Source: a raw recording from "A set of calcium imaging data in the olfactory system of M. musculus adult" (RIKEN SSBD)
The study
The collection holds in vivo two-photon GCaMP recordings (Olympus FV1000) from the adult mouse olfactory system: sensory neuron cell bodies, their axon terminals in glomeruli, and mitral/tufted cell dendrites and cell bodies. It compares activity during nasal airflow and during odors at several dilutions.

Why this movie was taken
It is trial 1 at airflow rate 200 (probably mL/min) in field anterior3 of the olfactory bulb; the same field was also recorded at rates 50, 100 and 300 and in repeat trials. GCaMP (variant not recorded) reports calcium in mitral/tufted dendrites in glomeruli. Both panels show the same 509 x 509 µm field, 1.99 µm per pixel. Left: fluorescence, fixed contrast, gamma 0.8, lightly smoothed. Right: dF/F against the 0-9 s mean, 4 µm blur: black no change, red +30%, yellow +80%, white +150% or more, blue -25%, cyan -50%. 104 frames, 0.429 s apart, 3-frame running mean, 0.0-44.2 s of a 45 s recording. Stimulus times are not recorded; onset near 13 s is only inferred from sampled trials of the series, and offset is unknown. No motion or bleaching correction; detector offset not subtracted. Sniffs are not resolved, and fast flicker or banding may be aliasing.

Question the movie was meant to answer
Does fluorescence in the mitral/tufted dendrites change during the recording with nasal airflow at this rate, and if so where, when and in which direction?

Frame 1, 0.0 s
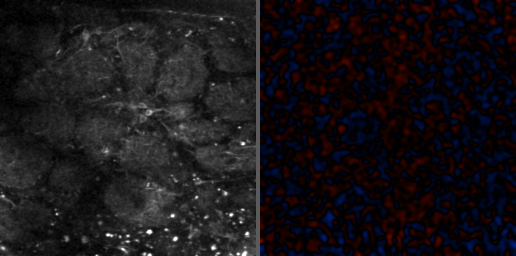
The mitral and tufted cells, the output neurons of the olfactory bulb, are at rest before the presumed airflow, with only weak calcium fluctuations. Their GCaMP-filled apical dendrites branch into tufts inside glomeruli, seen here as dim, finely textured rounded territories, mostly about 50-120 µm across. The darker seams between them probably hold unlabelled juxtaglomerular cells and vessels. Brighter processes run along these seams, and a cluster of small rings with dark centres among them looks like cell bodies whose nuclei exclude the sensor, possibly external tufted cells; thick processes run from two of them to a small neighbouring glomerulus. The intense puncta at one edge of the field are of uncertain origin and can't be read as activity.

In each glomerulus, axons of sensory neurons sharing one receptor type release glutamate onto these tufts, while local interneurons inhibit both. Other work shows that airflow alone excites sensory axons in about half of glomeruli, to differing degrees (PMC13116878), so it could excite some glomeruli here and, through inhibition, suppress others. This trial tests that at rate 200.

The dF/F map is mostly fine, mixed-sign noise near zero, as expected inside the baseline window. The glomerulus left of the ring-shaped cells sits about 2% below its own mean, which is no larger than its ordinary flicker. Low fluorescence does not mean silence, because ongoing activity is built into the baseline.

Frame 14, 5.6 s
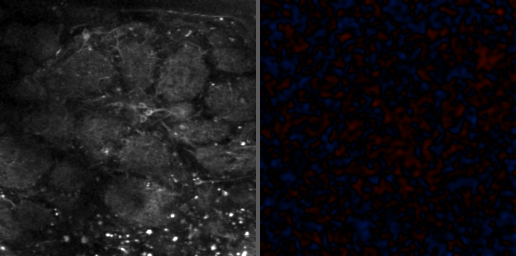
The mitral and tufted cells are still at rest, and no glomerulus shows a sustained calcium change before the presumed airflow. GCaMP in the tufts wavers within a few percent of its baseline mean, with the sign shifting from second to second. The faint dip at 0.0 s in the glomerulus left of the ring-shaped cells has gone, so it is best treated as a passing fluctuation or noise.

The oval glomerulus near the field's upper edge, beyond the large rounded one, is about 3% above baseline now and was so at 2.6-3.4 s, with a return to baseline in between. Weak spontaneous or breathing-linked input shared by its tufts could do this, but the rise is too small and intermittent to count as a response.

The ring-shaped cell bodies in the central seam keep their outlines and show no calcium change of their own. The field stays in place to well under a micrometre, so focal or lateral shift is unlikely to be shaping these weak fluctuations much.

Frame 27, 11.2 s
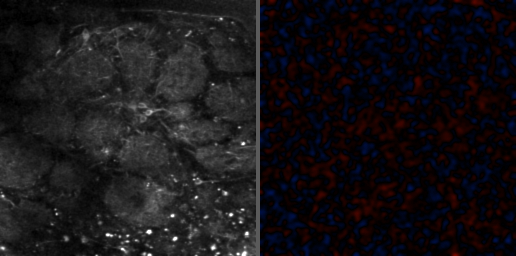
The mitral and tufted cells remain near rest, but two brief, local calcium rises stand out slightly from the flicker. At about 6.4-7.3 s, a small spot at the edge of the large lower glomerulus brightened, and it was gone by 8.6 s. This was perhaps one dendrite or periglomerular process, although dim baseline there exaggerates dF/F.

The second rise is a little more convincing. At about 9.4-10.3 s, the upper half of the glomerulus left of the ring-shaped cell bodies rose together by about 4%, then was fading by 11.2 s; the upper-left glomerulus lifted more faintly, by about 2%. Tufts sharing a glomerulus receive the same sensory input and are coupled to one another, so a spontaneous or breathing-linked burst could lift them together. External tufted cells are known to drive such bursts, but the ring-shaped cells show no clear matching rise. The change is only about twice the glomerulus's own flicker and precedes the inferred onset, so it is probably background activity. The upper oval glomerulus noted at 5.6 s has not stayed raised.

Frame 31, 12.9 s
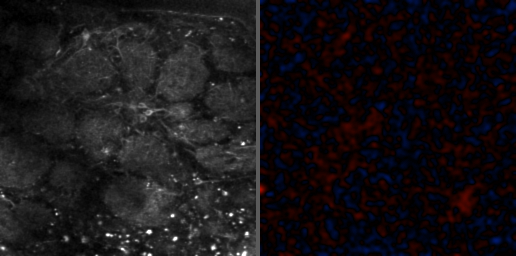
The mitral and tufted cells show scattered weak calcium rises just before the inferred airflow onset, but no field-wide response. Tufts in the upper part of one glomerulus beside the ring-shaped cell bodies rise together by 12.0 s and stay up through 12.9 s. The glomerulus on the other side of those cells is raised at 11.6-12.0 s, then fades. The glomerulus below them sits faintly under baseline from 12.0 s, so neighbouring glomeruli are fluctuating independently. Lateral inhibition could contribute, but the dip is near noise.

A bright, branched cell body in the upper seam, probably a juxtaglomerular neuron, brightens at 12.0-12.4 s and is fading at 12.9 s. This may be a short burst, although a small focal shift could mimic it.

A dim patch among the puncta rises only at 12.9 s. Frame averaging mixes in slightly later signal, so this could be the first airflow response or another spontaneous event; whether it persists will help decide.

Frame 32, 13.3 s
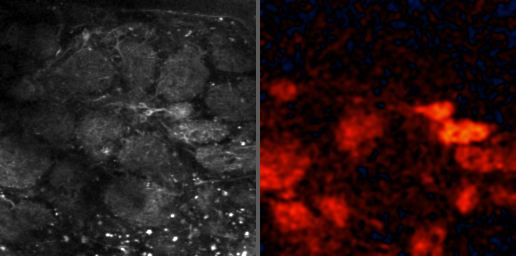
The mitral and tufted cells now respond strongly: within one frame, calcium rises together in tufts of many glomeruli, at the time inferred for airflow onset. The small glomerulus beside the ring-shaped cell bodies and the elongated one below it lead, at roughly +35-45%. Several others, including the large edge glomerulus, reach about +15-25%. The rises fill whole glomeruli and stop at their borders while outlines stay put, which argues against a focal shift.

The upper glomeruli, the central one and the large lower one hardly change yet. Their sensory input may be weaker or later. For the upper ones, timing of the scan may also contribute, because each image is probably built line by line over most of the 0.43 s between frames: even within the large edge glomerulus the rise grows from about +9% at its top to over +20% at its bottom. Scan order can't explain everything, since the central glomerulus is still flat while glomeruli above and below it rise. No glomerulus shows coherent suppression yet.

The strongest small glomerulus's signal tapers along the process that joins it to the ring-shaped cells, suggesting that they send their dendrites there. The patch raised at 12.9 s has persisted and strengthened, so that was probably the response's leading edge, advanced by frame averaging.

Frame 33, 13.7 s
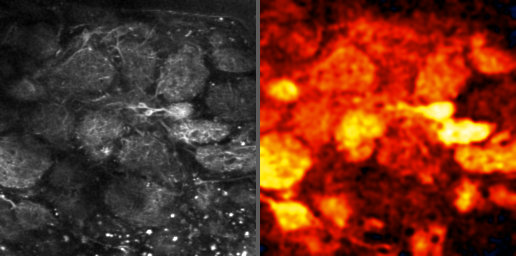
The mitral and tufted cells' response deepens and spreads: within one frame, most glomeruli in the upper two-thirds of the field join in. The small glomerulus by the ring-shaped cells and the elongated one below it climb above +100%, while other early responders, including the large edge glomerulus, pass about +60-80%. The upper and central glomeruli, nearly flat at 13.3 s, now reach roughly +25-45%. Their lag could reflect weaker or slower sensory input, or spread of excitation through the local circuit. Part of the upper glomeruli's lag may simply be scan order, but the small glomerulus above the large edge one, scanned at almost the same moment as the lower parts of the upper glomeruli, started clearly earlier, so some of the difference is probably real. Frame averaging blurs the exact lag.

Calcium also rises between glomeruli, which may reflect crossing dendrites or out-of-focus light from active tufts. The signal now runs from the small glomerulus along the joining processes into two of the ring-shaped cells, strengthening the idea that they are tufted cells serving it.

The large lower glomerulus and one near the opposite edge still change little, at about +12%. No glomerulus shows clear suppression.

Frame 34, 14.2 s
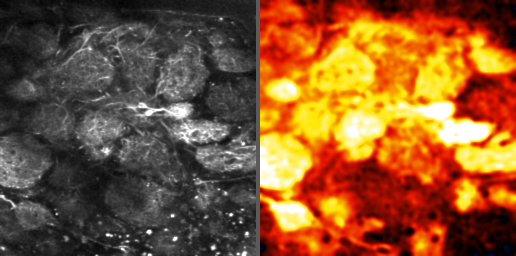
The mitral and tufted cells' calcium is still climbing steeply about a second after onset. Continued sensory drive probably outpaces calcium clearance, although slow GCaMP kinetics and frame averaging stretch the rise. The small glomerulus by the ring-shaped cells and the elongated one reach the +150% display limit, so any plateau there would be hidden. The large edge glomerulus and the one left of the ring-shaped cells approach it, while the upper glomeruli roughly double their rise to about +55-90%. Early leaders remain strongest, consistent with input strength helping to set both lag and size.

The large lower glomerulus and the one near the opposite edge reach only about +20-27%. The latter's interior exceeds the dark seam along its upper and outer-left border, which stays near +10%, so its own tufts are probably weakly excited rather than merely catching scattered light.

Bright puncta stay nearly flat as surrounding tissue rises, suggesting static fluorescence, perhaps autofluorescent or saturated, rather than active neurons. No glomerulus is clearly suppressed.

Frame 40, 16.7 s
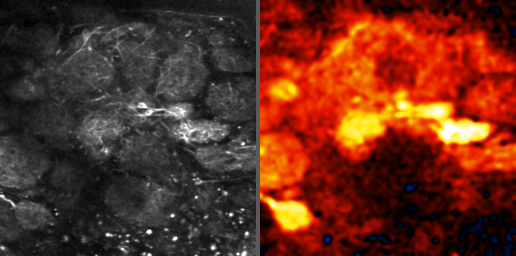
The mitral and tufted cells' response peaks at about 14.6 s and then declines, at different rates in different glomeruli. The large edge glomerulus falls from near the display limit to about +45%, and the upper glomeruli drop to roughly +25-45%. The central one, near +60% at peak, returns almost to baseline by 16.3 s. By contrast, the small glomerulus and its brighter ring-shaped partner cell, together with the elongated one, remain above +100%, and the one left of those cells near +75-85%.

If airflow continues, receptor adaptation and inhibition, both of sensory terminals and of the tufts, probably curb the response. If it has stopped, these are differing decays, and hidden peaks make comparison uncertain.

The weak glomerulus near the opposite edge peaks with the others, at about +40%, but eases only to about +30% while most neighbours lose more than half their rise. Its drive is therefore small but relatively slow to adapt. The large lower glomerulus, which peaked near +20%, returns almost to baseline with only isolated negative specks, so suppression is still not established.

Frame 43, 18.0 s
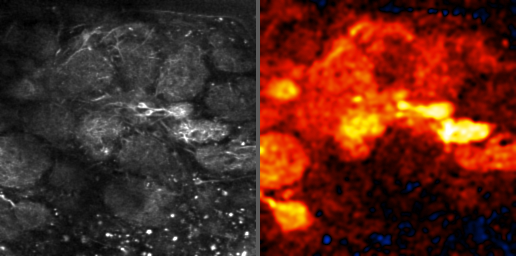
The mitral and tufted cells settle into a slower, uneven decline, with sustained calcium increasingly confined to the strongest glomeruli. The small glomerulus, its brighter ring-shaped partner cell and the elongated glomerulus stay near or above +100%, while the second partner cell has fallen to about +60%. The glomerulus left of those cells and the corner one with the bright process ease to about +60-70%, while the large edge glomerulus holds near +40%. Such slow decay several seconds after onset suggests continuing sensory input, though slow calcium clearance or a slow GCaMP variant could contribute.

The weak glomerulus near the opposite edge now loses its small rise, falling steadily from about +30% at 16.7 s to +12%. Its drive faded later than that of most weak responders; it may have adapted, dropped below threshold or been curbed by local inhibition.

The central and large lower glomeruli remain near baseline. Negative patches spread among the puncta, but they are scattered, dim and match no glomerulus, so they are not evidence of neural suppression.

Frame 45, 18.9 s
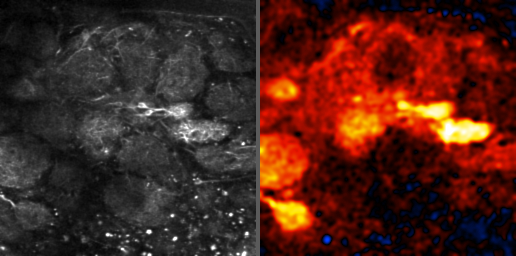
The mitral and tufted cells keep separating into glomeruli that hold their calcium and glomeruli that lose it. The elongated glomerulus, the small one with its brighter ring-shaped partner cell, and the corner one hold or climb by a few percent, and the large edge one stays level, whereas the one left of the ring-shaped cells eases from about +70% to +55% and the broad upper signal fades modestly. A single global cause, such as focus drift or bleaching, would not easily produce such differences; continued but unequal sensory drive is more likely, with different local inhibition or calcium clearance also possible.

The middle upper glomerulus falls to about +12% while tissue around it stays near +20-30%. Its own tufts have probably largely stopped responding, and the raised rim belongs to neighbouring tufts and to processes in the seam, so the surrounding signal is not just uniform scattered light. A compact spot above the glomerulus left of the ring-shaped cells also outlasts its surroundings, perhaps a juxtaglomerular cell body.

Negative specks spread slightly around the puncta, but still fill no glomerulus.

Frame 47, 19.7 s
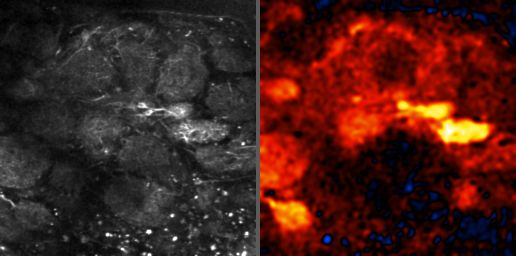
The mitral and tufted cells now lose calcium together in glomeruli that had been holding it. The glomerulus left of the ring-shaped cells falls proportionally fastest, from about +55% to under +40%, and the large edge glomerulus and the small one above it ease too. The elongated glomerulus, the small one with its ring-shaped partner cells, and the corner one lose a smaller share of their rise. The plateau at 18.9 s was therefore only a pause for several of them. A shared fall about six seconds after the inferred onset could mean the airflow has ended or weakened, but adaptation or building inhibition would look similar over so short a stretch.

One compact patch among the puncta goes the other way, climbing from about +10-15% to about +30% by 19.7 s. This may be a spontaneous or delayed local burst, and it argues against a field-wide dimming. A few negative specks now enter the central glomerulus without filling it, so suppression there is possible but unproven.

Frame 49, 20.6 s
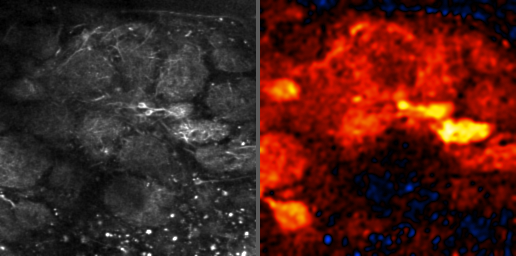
The mitral and tufted cells' shared decline gives way to a modest, uneven rebound, so some glomeruli are probably still receiving drive. The small glomerulus above the large edge one regains most, from about +43% to +57%. The glomerulus just below the elongated one, crossed by fine processes, climbs from about +20% to nearly +30%, and the one above the elongated glomerulus, at the edge, from about +11% to +20%. The upper glomeruli regain several percent too, including the middle one. The strongest glomeruli do not join in: the elongated one falls from about +94% to +84%, the small one from +80% to +67%, and the corner one eases.

This weakens the idea at 19.7 s that the airflow had ended, though a breathing-linked or spontaneous burst could also lift weak glomeruli.

The patch among the puncta fades back to about +10%, so its rise was brief. Negative specks gather into a small patch in the dim half of the large lower glomerulus from 20.2 s. Local inhibition could produce this, but it averages only about 1% over the glomerulus and does not fill it.

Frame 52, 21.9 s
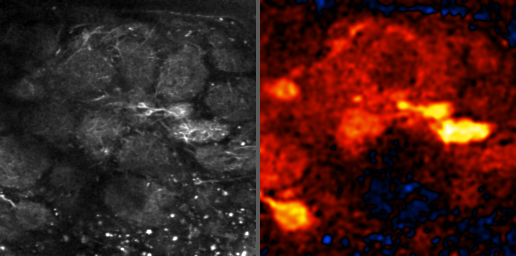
The mitral and tufted cells in the strongest glomeruli now regain calcium while most weaker ones let theirs go. Tufts in the elongated glomerulus climb from about +84% to +95% by 21.5 s, the small glomerulus peaks near +80% at the same time, the one left of the ring-shaped cells recovers slightly to about +36%, and the corner glomerulus rises to just over +60% by 21.9 s. The small glomerulus's ring-shaped partner cell dims towards the end. Meanwhile the upper glomeruli, the large edge one and the fine-process one below the elongated glomerulus fade by 21.9 s, so the 20.6 s rebound in weak glomeruli was brief.

Renewed rises this late make ongoing airflow more likely than passive decay. Staggered crests in neighbours argue against a field-wide artefact; fluctuating sensory input could cause them, perhaps sharpened by lateral inhibition. The strongest glomeruli crest at nearly the same time in repeat trials of this field, so the fluctuation is probably tied to the stimulus rather than spontaneous.

The negative patch in the large lower glomerulus persists and extends into more of it, averaging about -2%. Weak suppression is now more plausible, but slow drift could still contribute to so faint a dip.

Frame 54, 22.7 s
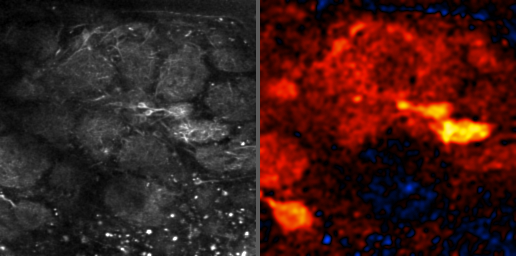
The mitral and tufted cells end their latest burst in most of the strongly driven glomeruli at once. Tufts in the elongated glomerulus lose about a quarter of their rise, from roughly +94% to +71%, and those in the small one fall from about +72% to +55%, with the ring-shaped partner cell dimming more gently. The glomerulus left of those cells drops from about +35% to +20%, the small one above the large edge glomerulus from about +48% to +32%, and the corner glomerulus from just over +60% to below +50%. The large edge and upper-left glomeruli hold or creep up, so this is not a uniform dimming.

Falls of this size within a second show that calcium clearance and GCaMP can follow such changes here. The long plateau in the strongest glomeruli therefore probably reflected renewed calcium entry rather than slow sensor decay, although near-saturated sensor could have prolonged it. Waxing and waning sensory drive would fit.

The negative patch in the large lower glomerulus persists at about -3%, and specks now cluster at the central glomerulus's edge. Sustained weak inhibition gains some support, but slow drift remains possible.

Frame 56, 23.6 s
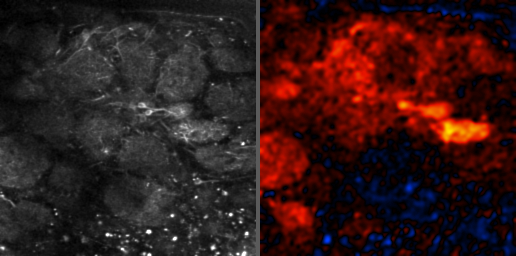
The mitral and tufted cells in the most strongly driven glomeruli now lose calcium quickly, probably because their sensory drive is weakening or has ended. The corner glomerulus drops first, from about +48% to +32% by 23.2 s. The elongated glomerulus and the small one with its ring-shaped partner cell barely move until then, but fall together by 23.6 s, to roughly +50% and +40%. The partner cell body dims with its glomerulus, as expected if they share input.

This continues the fall at 22.7 s after a one-frame pause and is among the steepest losses in these long-lasting responders since their peak, about ten seconds after the inferred onset, so airflow offset is a good candidate. Another trough in fluctuating input remains possible. The upper glomerulus nearest the branched processes returns to its 22.7 s level of about +24% after a brief rise, and the large edge glomerulus is still near +18%, so any offset decay is uneven.

Faint negative specks now spread through the central glomerulus as well as the large lower one, averaging only about -1% and -3%. Inhibition may be outlasting or replacing weak excitation there, but slow drift could look the same.

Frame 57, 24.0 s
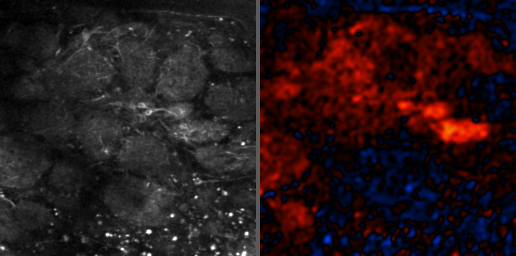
The mitral and tufted cells now lose calcium across nearly all responding glomeruli, making withdrawal of sensory drive, probably airflow offset, the leading explanation. The large edge glomerulus and the upper one nearest the branched processes, which had nearly held at 23.6 s, now join in: the former falls from about +18% to +10%, the latter from about +24% to +15%. The elongated glomerulus continues down to roughly +30%, the small one to just over +25%, and its ring-shaped partner cell to about +35%. The lag between glomeruli was therefore only about one frame, which frame averaging blurs. A deep trough in continuing input is still possible.

As excitation fades, faint negative signal covers more of the central glomerulus and appears in the one near the opposite edge, though both average only 1-2% below baseline. Outlasting inhibition or reduced spontaneous input could lower their calcium, but negative patches also grow outside glomeruli, so slow drift probably contributes.

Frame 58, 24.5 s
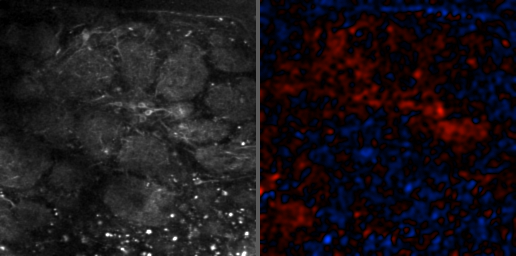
The mitral and tufted cells are now clearing calcium throughout the responding region, as expected if sensory drive has ended. The elongated glomerulus loses two-thirds of its remaining rise in one frame, from about +30% to +10%, and the ring-shaped partner cell falls to near +13%. Their small glomerulus drops similarly, except for a compact spot within it that stays above +20%, perhaps a dendrite that clears calcium more slowly. The large edge glomerulus is now close to baseline, whereas the corner one and the broad upper-left signal keep a few percent more.

More than a second of continuous, steep decline, with no rebound, strengthens airflow offset over another brief trough, though the stimulus timing remains inferred.

The glomerulus left of the ring-shaped cells, one of the strong responders, was still weakly raised at 24.0 s and now averages about 3% below baseline. Inhibition outlasting the lost excitation could produce this undershoot. Drift or bleaching could equally be uncovered as the response subsides, so undershoot is not yet established.

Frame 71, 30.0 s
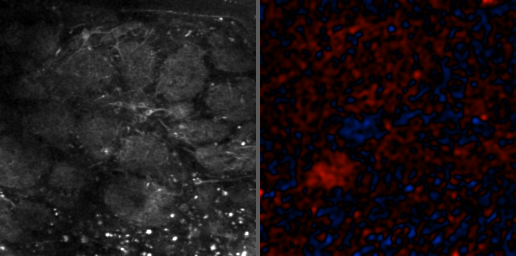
The mitral and tufted cells have lost most of the airflow response. Tufts in the elongated glomerulus reach baseline by 25.3 s, the compact spot in the small one fades between 26.2 and 27.5 s, and only weak, diffuse calcium remains in the upper glomeruli. No rebound follows in the strong responders, so airflow offset is now more likely than another trough.

The glomerulus left of the ring-shaped cells fills with a coherent dip of about -6% from 25.3 s, easing slightly to about -4% by 30.0 s. Meanwhile the central and large lower glomeruli return near zero, which argues against bleaching as their cause. The field has slid sideways by only about 0.6 µm, and correcting for that leaves the dip in place. A similar dip follows the response in repeat trials, so an undershoot after strong excitation is likely; outlasting inhibition or reduced tonic input could cause it.

The small dim glomerulus beside the large lower one does the opposite: its tufts rise together by about 9% at 26.2 s, weaken slightly, then reach about +13% at 30.0 s. Smaller late rises recur there in repeat trials, which favours an off-response or release from inhibition over a chance burst.

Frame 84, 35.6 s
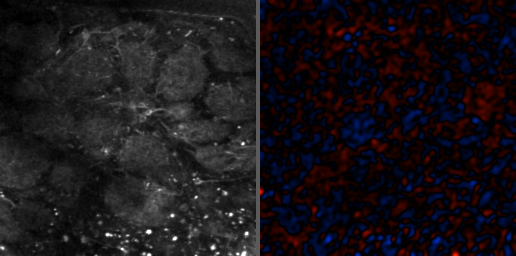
The mitral and tufted cells now show brief, glomerulus-specific calcium bursts after the airflow response has decayed. As tufts in the small dim glomerulus fade from their 30.0 s peak, those of the central glomerulus rise together to about +10% at 30.9-31.8 s, then ease to about +4% by 33.9 s. Tufts in the edge glomerulus beside the large rounded one rise by about 8% from 30.5 s, and stay weakly raised, near +5%, through 35.6 s. The fine-process glomerulus and the middle upper one lift by about 6%. Their differing durations and sharp borders make a focal shift unlikely. Spontaneous or breathing-linked input, amplified among tufts sharing a glomerulus, could explain them; post-stimulus rebound is also possible.

The glomerulus left of the ring-shaped cells recovers most of its dip by 33.5-34.3 s, to about -2% in its deepest part, but is down again at about -4% by 35.6 s. Its level therefore fluctuates, as expected of tonic input or inhibition that waxes and wanes rather than of bleaching. Thin negative streaks along nearby processes hint that slight displacement affects fine structures. The upper glomeruli's residual calcium has mostly cleared.

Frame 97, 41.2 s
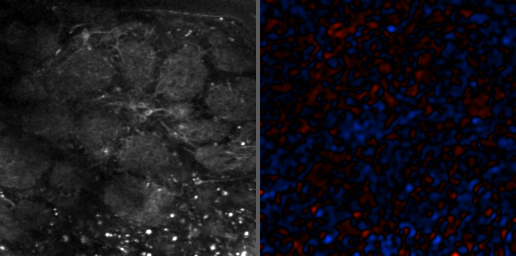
The mitral and tufted cells are back to low background activity, with weak calcium bursts confined to single glomeruli. Tufts in the edge glomerulus beside the large rounded one lose their rise by 36.9 s, regain about +5% at 38.6-39.5 s, then largely lose it again. The rise at 35.6 s was therefore one of several bursts rather than a sustained change. The central glomerulus is raised by 3-4% at the same time, mainly in one half, and the fine-process glomerulus follows faintly at 39.0-39.5 s; both are near baseline by 40.3 s. Such near-coincidence could reflect shared breathing-linked input or chance overlap of spontaneous bursts. This edge glomerulus was quieter before onset, so altered excitability after the airflow remains possible.

The glomerulus left of the ring-shaped cells stays near -4 to -5%, easing slightly during those bursts. A dip this long after the presumed offset is hard to attribute to inhibition alone; lower tonic input is another possibility. Fixed positive and negative streaks along neighbouring processes, with faint negative signal now spreading outside glomeruli, show that slight displacement affects fine structures.

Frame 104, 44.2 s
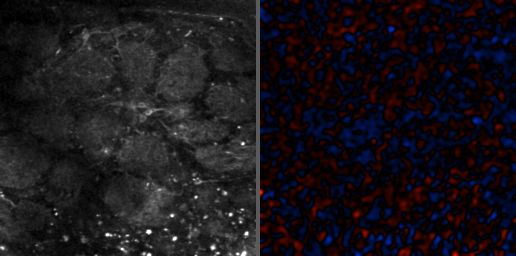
The mitral and tufted cells end the recording at low background activity, still producing weak bursts in single glomeruli. Tufts in the edge glomerulus beside the large rounded one rise together by about 4% at 42.5-42.9 s and fall back by 43.8 s, while the elongated glomerulus and the small dim one stay within 1-2% of baseline. Spontaneous or breathing-linked input could drive these repeated bursts.

The glomerulus left of the ring-shaped cells loses most of its dip at 42.5-43.3 s, then regains it, near -4%, by 44.2 s. The large lower glomerulus goes from about -3% at 41.6 s to about +2%. Bleaching cannot reverse, so it contributes little here; fluctuating tonic input fits better.

Overall, this trial shows strong, unequal excitation beginning near 13 s and decaying fully from about 23 s. A small dip in one strong responder follows, but suppression of neural activity is not proven.

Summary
Mitral and tufted cells send apical dendrites into glomeruli, where sensory axons sharing one receptor type excite them and local interneurons restrain them. Until about 12.5 s, their tufts showed only weak, local calcium fluctuations of a few percent. At 12.9-13.3 s, the presumed airflow onset, calcium rose together in many glomeruli. By 13.7 s, most of the upper two-thirds of the field was active, led by the small glomerulus beside the ring-shaped cells and the elongated one below it. The response peaked near 14.6 s, beyond the +150% display limit in places.

Glomeruli then diverged. The central one was near baseline by 16.3 s, while the small and elongated ones stayed high, waxing and waning, until about 22 s. Adaptation, inhibition and fluctuating input could all shape these differences; because similar crests recur in repeat trials, they are probably tied to the stimulus rather than to free-running breathing. From 22.3 to 25.3 s most of the remaining calcium cleared, probably as airflow ended. Weak bursts of about 4-13% confined to single glomeruli followed until 44.2 s.

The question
Yes: fluorescence increases strongly, in most glomeruli but unequally. The rise starts at 12.9-13.3 s, is widespread at 13.7 s, narrows towards the strongest glomeruli by 19.7 s and is falling steeply at 24.0 s; at 44.2 s the field is back near baseline. Whole glomeruli brighten within fixed borders, and the field slides by less than 1 µm, so motion cannot explain it. The large lower glomerulus responds least, peaking near +20%.

The movie answers where, when and upward direction clearly, but suppression and cause only partly. In five other recordings of this field (two at rate 200, one each at 50, 100 and 300), calcium rises in the same frames, so the onset is locked to the trial. The first peak is similar in most strong glomeruli even at 50, but the later plateau depends on rate: the small glomerulus averages about +15-20% at 17-22 s at 50 and 100, +85-90% at 200 and +110% at 300. The plateau therefore follows flow, whereas the first peak could include a pressure step or trace odor. Stimulus times and a no-flow control are still missing.

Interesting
1. Two ring-shaped cell bodies are joined to the small glomerulus by visible processes and brighten with it (13.7 s); one stays bright (19.7 s), and both are dimming with it by 24.0 s. They may be external tufted cells serving that glomerulus. Fairly confident that they connect, less of their type; fill the cells, or image in three dimensions while recording both.

2. Glomeruli differ in duration as well as size: at 19.7 s the middle upper one is down to about +12% while the elongated one is still above +90%. Receptor-specific adaptation or local inhibition could cause this. Confident of the difference, not its cause; image sensory terminals in the same glomeruli, and block inhibition locally.

3. The glomerulus left of the ring-shaped cells responds strongly, then dips by about 6% from 25.3 s, and is still near -4% at 44.2 s. The dip survives realignment and recurs after the response in the other trials at 200 and 300, so it is probably a real undershoot. Outlasting inhibition or lowered tonic input could cause it. Moderately confident of the dip, not of its cause; record sensory terminals and tufts together, with longer baselines and sniff recording.

